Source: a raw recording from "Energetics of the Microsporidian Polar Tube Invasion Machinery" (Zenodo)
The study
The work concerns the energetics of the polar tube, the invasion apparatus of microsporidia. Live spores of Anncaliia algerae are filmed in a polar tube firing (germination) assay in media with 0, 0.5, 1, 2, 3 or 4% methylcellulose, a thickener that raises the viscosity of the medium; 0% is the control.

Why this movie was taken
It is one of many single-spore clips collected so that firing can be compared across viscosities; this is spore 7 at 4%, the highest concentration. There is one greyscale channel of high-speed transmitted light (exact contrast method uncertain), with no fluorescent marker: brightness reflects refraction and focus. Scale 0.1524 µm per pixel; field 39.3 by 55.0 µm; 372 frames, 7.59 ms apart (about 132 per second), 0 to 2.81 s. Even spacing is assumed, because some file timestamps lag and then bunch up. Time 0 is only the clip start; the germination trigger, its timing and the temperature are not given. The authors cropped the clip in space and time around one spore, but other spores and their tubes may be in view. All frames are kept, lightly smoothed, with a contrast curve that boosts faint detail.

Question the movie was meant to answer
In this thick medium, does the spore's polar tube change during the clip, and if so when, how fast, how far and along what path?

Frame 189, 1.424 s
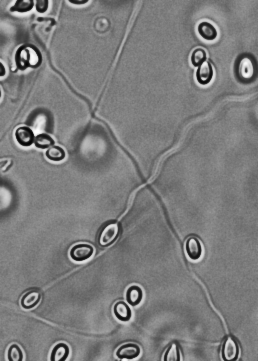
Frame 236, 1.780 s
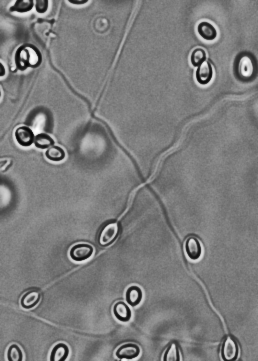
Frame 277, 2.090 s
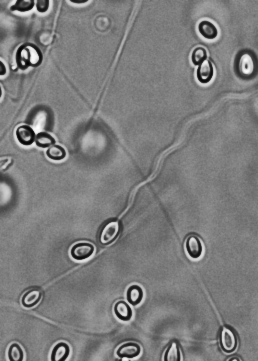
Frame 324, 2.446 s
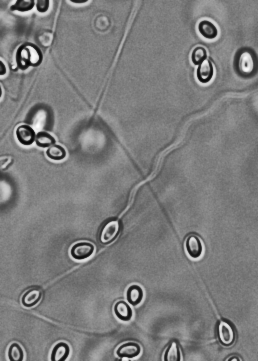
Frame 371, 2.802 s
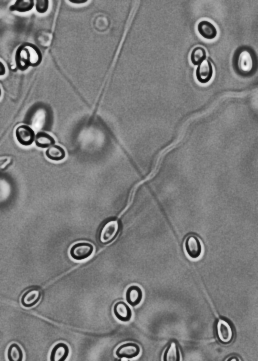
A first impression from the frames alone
The filled tube may act as a spring-loaded reservoir whose recoil ejects the cargo. Frames: the sphere starts swelling at about 1.91 s, the tube thins and straightens at about 1.97-2.04 s, and the sphere reaches a little under 2 µm as the tube thins. Calculation: a 2 µm sphere holds about 4 µm³, which equals the contents of a 60 µm tube with a lumen of only about 0.3 µm. The tube alone could therefore have stored nearly all the released volume during the static second. Inference: the last step may be powered by elastic energy in the stretched wall, released once the tip opens, and not by spore pressure at that moment. The sphere starting before the tube thins suggests that tip opening is the trigger. Shortening after cargo release is known; wall recoil as the ejection pump would be the new part. The lumen width was not measured.

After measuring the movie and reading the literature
Filled polar tube empties as its cargo balloons
When this parasite's ejected tube delivers its cargo, a small bead forms at the tip, then the whole tube abruptly fades and pulls straight while the bead grows to about 2 µm; what pushes the cargo out, a recoiling tube wall or the spore, cannot be told from these movies.

The test the claim most needs could not be run. The tube is at the resolution limit: its apparent width is the same before and after (0.38 and 0.46 µm) while its contrast halves. Contrast mixes width with contents, so volume lost by the tube cannot be compared with volume gained by the sphere. No filled tube was cut.

What is seen is clear. After firing, the tube of Anncaliia algerae spore 7 lies still and wavy for about a second. At frames 253-255 a bead forms at its tip. About ten frames later, within about 45 ms, the shaft loses half its contrast and straightens, the bead grows to about 2 µm, and the spore is drawn tipward, 3 µm by the clip's end. Neighbours stay nearly still. With the main movie, 4 of 6 movies show abrupt fading with cargo appearing at the tip, including one without methylcellulose; spore 6 was judged by eye. Spore 1 stays filled. Spore 11 makes a bead of about 1.1 µm and keeps about 92% of its contrast for 0.42 s, so a bead alone does not release the tube there.

The mechanism, recoil of a stretched wall as the pump, remains open. A volume of 4 µm³ would need a 0.25-0.43 µm lumen, possible but unmeasured. Sphere growth trails the fading and continues after it stops, so one-for-one transfer is not shown. Direction of collapse is inconclusive. In a mid-shaft range chosen afterwards, fading runs from the spore side tipward in 3 of 3 movies, against a tip-first release. But none of the 3 shows a full-length trend, segments near the spore are late, and in spore 8 the most distal segment and the tip coil fade early. Spore silhouettes change little or grow, which fits recoil but cannot exclude a hidden inward dent, as the source paper proposes.

I favour contents leaving into the sphere while a compliant wall relaxes; driver and wall narrowing are inferred. The contrast curve and the straightening could bias segment timing, though not the event itself.

Nearest in print is the V. necatrix study: wide filled and narrow empty tubes, with wall contraction likened to recoil after ejection. Reduced waviness and shortening are already reported for A. algerae. What is left is the frame-by-frame timing. Recoil as a pump was not found in five searches, and these movies neither establish nor exclude it.

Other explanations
1. The handed claim, wall recoil triggered by tip opening is the main pump (about 20%). Tests it needs: tube width and volume budget (not possible here), laser-cut filled tubes (not run by anyone in these data), direction of collapse (run, inconclusive). FOR: bead precedes collapse; spore pulled tipward; needed lumen is within the blur limit and below the 600 nm enlargement quoted in PMC10468886; spore 8's coil and most distal segment fade early; spore 10's silhouette shrinks only about 1% and spore 7's outline does not fall. AGAINST: mid-shaft fading runs spore side to tip in 3 of 3 movies, but post hoc; spore 11 holds a bead 0.42 s without collapse (1 of 1 such case), so a bead alone is not a sufficient trigger, unless its tip was not truly open; growth lags fading.
2. Spore-side drive at that moment, by inward buckling or bubbles, the source paper's proposal (about 20% as sole driver). FOR: their EM of buckled empty spores; mid-shaft order. AGAINST: almost unchanged silhouettes (6.70 to 6.62 µm² in spore 10), weak because a dent can hide in a silhouette.
3. Focus change or drift alone (under 3%). AGAINST: neighbours stable, same fall in bright and dark segments, spore 10 does not travel.
4. Late sphere growth is swelling or defocus, not delivery (about 60% for the late part, inferred). FOR: spore 8 goes 3.6 to 6.3 µm³ from f307 to f382 with flat tube contrast; N. bombycis sporoplasms enlarge over minutes.

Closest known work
Nearest: PMC10931468 (opened), V. necatrix. Same: filled tubes wide with thin wall, empty tubes narrow with thick wall; wall said to contract again once the sporoplasm is ejected, likened to mechanical recoil; tube shortens after cargo emergence. Differs: static cryo-ET, recoil is a response to cargo, not the pump. Left as new: only the frame-by-frame timing of bead, contrast loss and sphere growth in A. algerae.
PMC7526891 (opened): same species and assay; three phases, round cargo at the tip, waviness reduced as cargo emerges, shortening afterwards (A. algerae 3%), incomplete firings. Differs: no tube contrast against sphere size.
PMC10865828 (opened), N. bombycis: 80-110 nm tubes without vesicles, 120-205 nm with; called elastic; sporoplasm enlarges later.
PMC10468886 (opened): review; tube elastic up to 600 nm, shortens.
PMC10942582 (opened): source; buckling or bubbles as drive.
PMC10229552, PMC10381864: seen in search only, not opened.

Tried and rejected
- Width before and after: no FWHM difference, so the volume budget cannot be tested.
- Arc length by path tracing: unreliable, under 1.5% change without consistent sign; shortening is inferred only from spore travel, mixed with straightening.
- Trend of t50 over all segments: not significant in any of 3 movies. The mid-shaft correlations (0.98, 0.99, 0.93) were computed after removing proximal segments, segments beside other spores and, in spore 8, a contrary distal segment; they are exploratory.
- Row-mean tracker for spore 8 discarded, dominated by neighbours; its pull is by eye.
- Sphere fits before f253 (spore 7) and f290 (spore 8) are mostly false edges.
- Spore 10 sphere not sized; spore 6 not quantified because focus changes during the clip.
- Could processing create it? The asinh curve compresses strong contrast and straightening shifts the tube inside a fixed window, so relative timing between segments could be biased; projection hides depth and an inward dent. None would create the abrupt fading plus sphere seen in raw frames. I did not test the timing bias.

